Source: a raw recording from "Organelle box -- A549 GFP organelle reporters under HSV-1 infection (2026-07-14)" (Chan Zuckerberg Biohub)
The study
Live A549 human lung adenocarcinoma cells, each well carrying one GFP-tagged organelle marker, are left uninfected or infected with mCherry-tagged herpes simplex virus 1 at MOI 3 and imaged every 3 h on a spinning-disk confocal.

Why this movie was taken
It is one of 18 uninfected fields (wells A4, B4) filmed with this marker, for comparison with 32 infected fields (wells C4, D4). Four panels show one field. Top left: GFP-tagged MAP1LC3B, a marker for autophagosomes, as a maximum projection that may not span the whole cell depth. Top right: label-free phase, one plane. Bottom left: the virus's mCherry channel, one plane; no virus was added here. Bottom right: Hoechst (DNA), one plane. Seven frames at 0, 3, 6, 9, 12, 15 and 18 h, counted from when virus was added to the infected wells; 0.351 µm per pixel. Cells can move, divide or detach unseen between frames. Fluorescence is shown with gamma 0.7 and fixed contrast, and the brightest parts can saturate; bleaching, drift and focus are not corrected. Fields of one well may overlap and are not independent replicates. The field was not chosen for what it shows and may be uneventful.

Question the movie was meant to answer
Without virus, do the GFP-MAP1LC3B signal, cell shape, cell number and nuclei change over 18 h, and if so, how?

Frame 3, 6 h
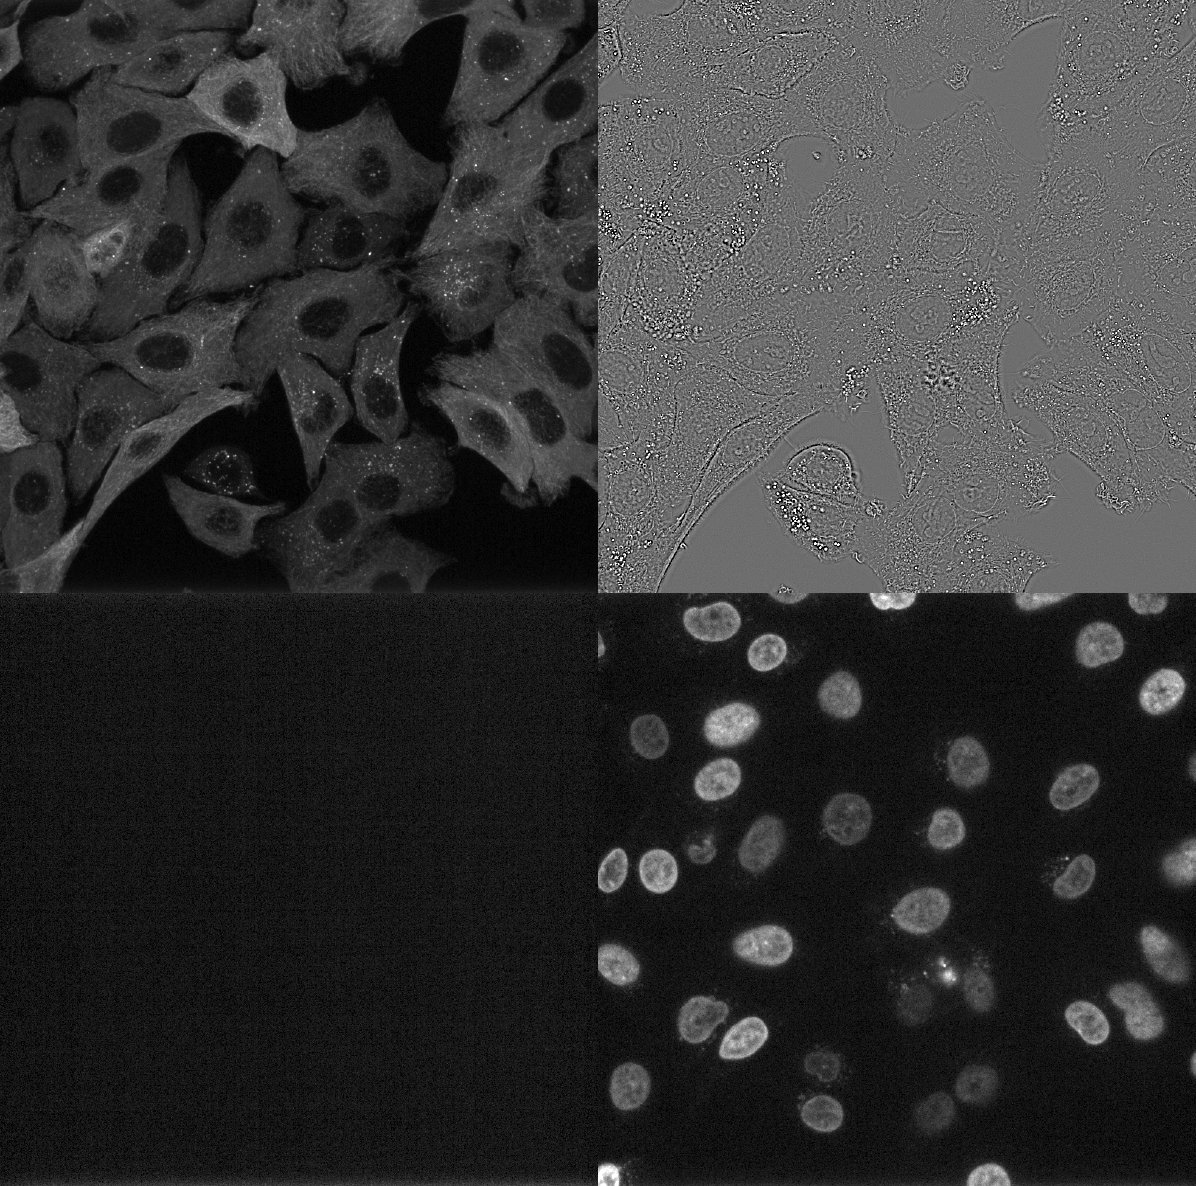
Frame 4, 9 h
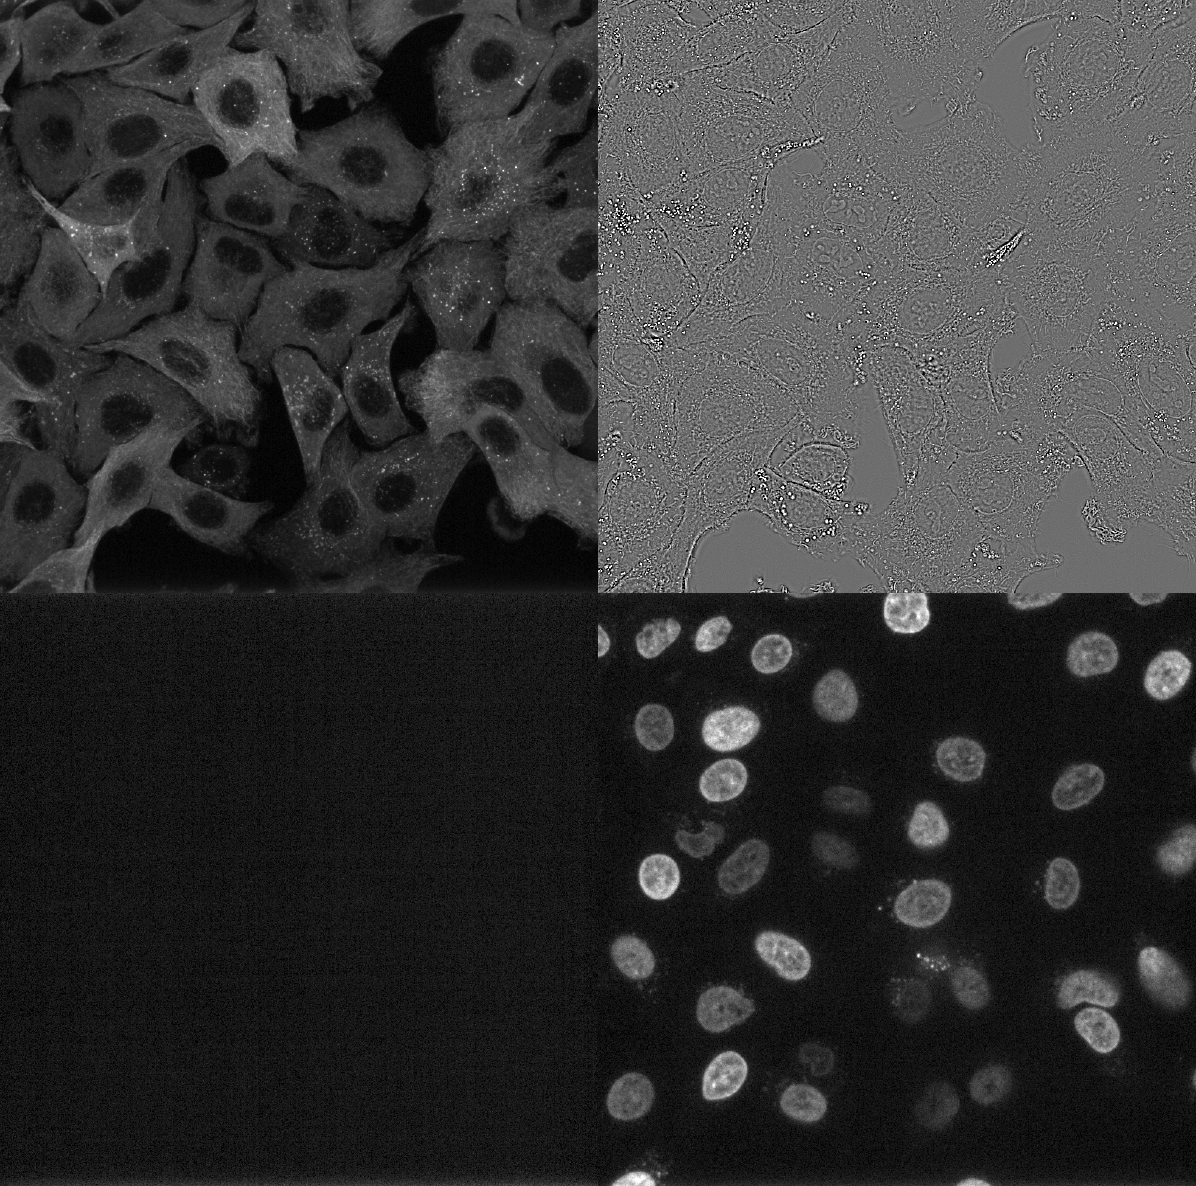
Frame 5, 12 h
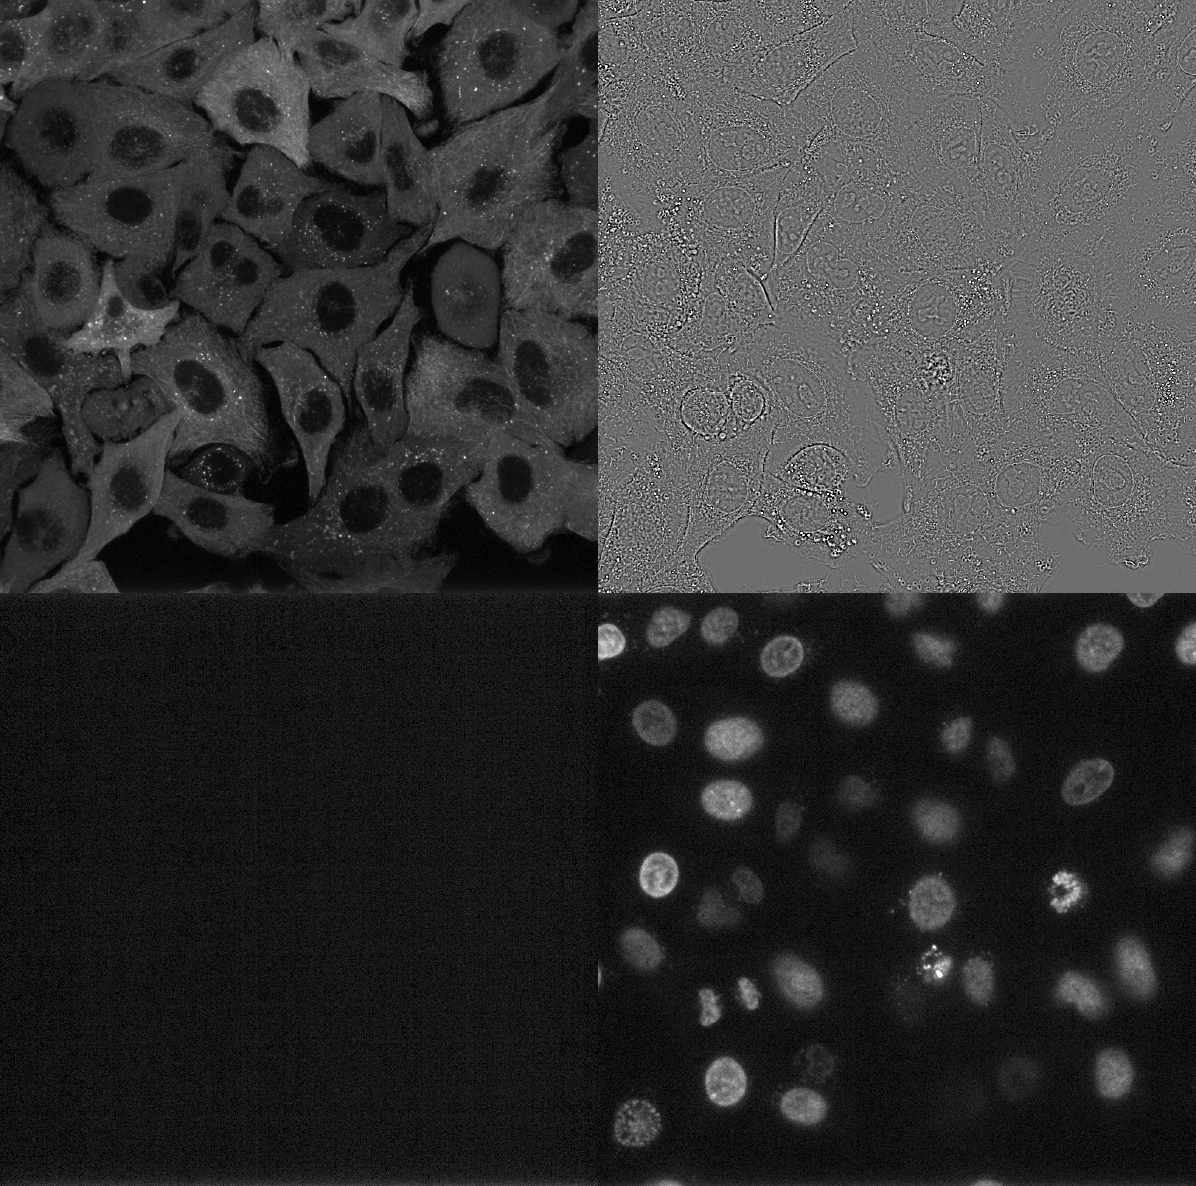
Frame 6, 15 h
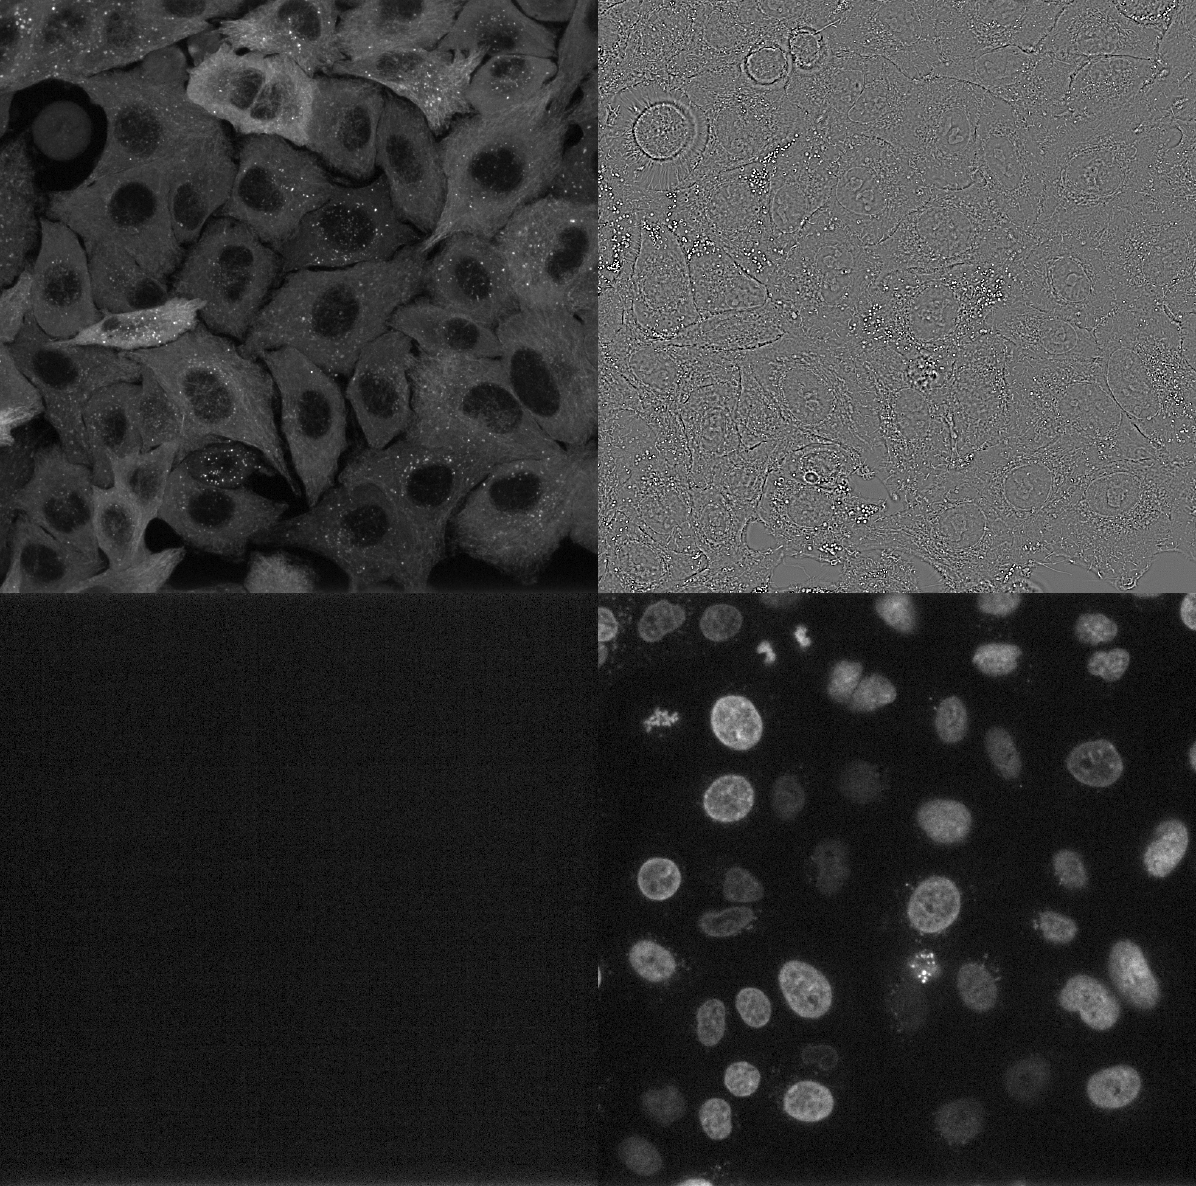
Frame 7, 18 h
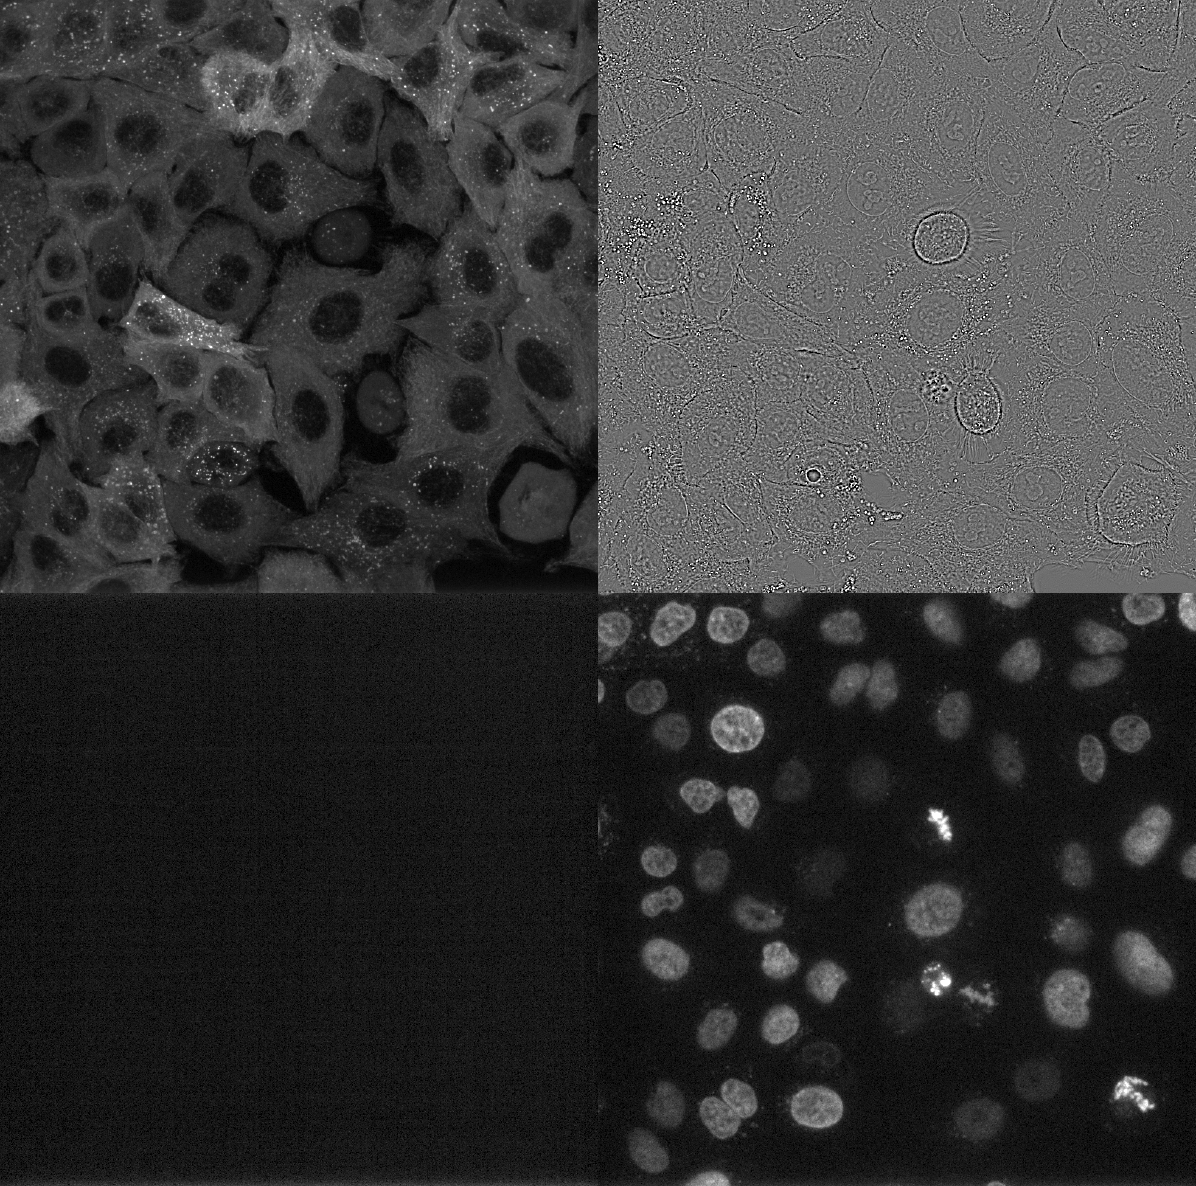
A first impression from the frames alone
Compact cell with bent nucleus respreads: possible recovery or entotic escape. The cell looked contracted around a compact, irregular nucleus at 6 h, had long processes and a crescent nucleus about twice as large by 9 h, and was elongated and puncta-rich at 15–18 h. A crescent nucleus suggests pressure from a vacuole or enclosed body. Recovery from stress, extrusion from between neighbours, and escape from inside another cell all fit; no enclosing membrane was visible. The 3 h interval leaves tracking uncertain.

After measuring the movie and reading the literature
Squeezed lung cancer cell flattens out again
In one uninfected culture, one small crowded lung cancer cell with a folded nucleus spread out again as its nucleus doubled in visible area, which fits ordinary crawling and flattening better than escape from inside another cell, though the cause was not tested.

The decisive tests could not be run: no membrane marker, caspase reporter, or stacks every few minutes. Only the shape change is seen; its cause is inferred, for one cell in one field.

Crowded cells constantly change footprint, and a nucleus seen from above looks small and folded when its cell is compact and broad when the cell flattens. A small GFP-LC3-bright cell can be followed through the movie. Between 6 and 9 h its nuclear slice grew from 62 to 128 µm², a doubling at three thresholds, while the field's median nucleus stayed level; its outline grew from 1928 to 3108 px. At 6 and 9 h no other nearby object is as bright. Such steps are uncommon: 7 of 136 linked nuclei in this movie and 12 of 320 in three others, unsorted for division or errors.

The cell looked elongated, with a two-lobed nucleus, at 3 h, so 6 h was probably a contraction, not the start of an emergence; that link is less certain. Puncta density was high but flat, 12.7-15.2 per 1000 px against 3.0-3.5 for the field.

The crescent does not show a vacuole. The 9 h notch holds LC3 cytoplasm (777 against 806), and the dark discs at 12-18 h carry nuclear Hoechst. One patch at 6 h is ambiguous. Rim dips at 6 h were at most 0.21, against 0.63-0.95 in the cleanest of five positive controls. Shallow dips in most sectors leave a tight vacuole possible. In published criteria a crescent nucleus belongs to the host.

In another field of the same well, 1 of 3 other uninfected movies, a compact cell on largely open substrate made a similar but smaller change, 93 to 139 µm². Two fields from well B4 showed no clear case by eye.

Projection could hide a vacuole or gap, and a single Hoechst plane could exaggerate nuclear growth: Hoechst mean times area rose about 1.5-fold. The growing projected cell area argues against focus alone. Bubble-like bodies at 0 h and later Hoechst specks favour earlier stress.

At about 70%, this is ordinary contraction and respreading of a motile, crowded cell with a lobed nucleus; recovery from stress overlaps with it (15%), and entotic escape is about 4%. Unfolding of wrinkled nuclei on spreading is described (PMC10308086), and release of inner cells too; only this single A549 anecdote is left as new. The record has no paper.

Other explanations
1. Recovery from mild stress or partial apoptosis, about 15%. For: small, dim, lobed nucleus at 0-6 h; bubble-like bodies at 0 h and Hoechst specks later (by eye); more LC3 puncta than the field. Against: no condensed bright DNA; puncta density flat. No caspase reporter. It overlaps with the favoured account.
2. Escape from inside another cell (entosis), about 4%. For: lies between or over neighbours; living inner cells can be released. Against: looked elongated at 3 h; no wide dark rim at 6 h. Test run: the GFP dip outside the rim, in 8 sectors, was 0-0.21 for the target at 6 h. Of five rounded cells with dark gaps tried as positive controls, the cleanest outline gave 0.63-0.95 in 8 of 8 sectors; another, clipped at one edge, gave 0.82 or more in 7 of 8; three outlines included neighbours or crop edges. The ordinary narrow gap around the target at 15 h gave 0.19-0.68. Working against this reading, 4 of 8 sectors in a check and 6 of 8 in a check had shallow dips (0.10-0.21), so a tight vacuole is not excluded. A crescent nucleus is classically the host's sign.
3. This cell is itself a host with an enclosed body or vacuole, about 4%. For: a smooth GFP-poor patch at 6 h with intermediate Hoechst (GFP 369; Hoechst 173, background 82, nucleus 366). Against: the dark discs at 12, 15 and 18 h have nuclear Hoechst (321, 360, 375); the 9 h notch is bright cytoplasm.
4. Focus change or tracking error, about 7%. For: one Hoechst plane; rising Hoechst total in the slice. Against: projected GFP area also grows; neighbours' median area is stable; GFP identity at 6-9 h.

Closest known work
Nearest: PMC10308086 (opened, passages): folded, wrinkled nuclei of rounded cells unfold and flatten as cells spread, within minutes and without needing volume change. Same: a folded compact nucleus becomes larger in projection with spreading. Different: a model compared with cells such as NIH3T3 fibroblasts spreading after attachment, not a crowded A549 cell. What is left as new is only one anecdotal A549 case.
PMC10907354 (opened, passages): 12-18% of internalised cells in MCF7 and MCF10A cultures were released and looked normal. Different: here no enclosure is shown.
PMC7563411 (opened, passages): criteria are cell-in-cell, crescent nucleus of the outer cell and an entotic vacuole. Different: only a bent nucleus is seen here.
Opening only: PMC6627020, nuclear deformation and recoil in confined migrating cells; PMC5655817, recovery after caspase activation; PMC8534269, LC3 distribution in migrating cells.

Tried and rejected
Cell outlines at 0, 3 and 18 h leaked into neighbours and were dropped. Phase gave no usable boundary. An automatic search for dim bent nuclei flagged the target at 0, 3, 6 and 9 h, as a positive check, but also merged or out-of-focus nuclei, so its counts are not used as rates. The first A_4_0 cell-area measurement failed (131115 px); the second gave 3500-4653 px at 6 h and 10445-11119 at 9 h, but the outlines were not inspected and the 9 h one may include neighbours, so it is not used. An automatic minimum-search sample at 15 h landed outside the nucleus (Hoechst 69) and was replaced by placed samples. Three of five positive-control rim outlines were poor. Shift estimates were small in GFP and Hoechst (about 6 px at most) and unreliable in phase.

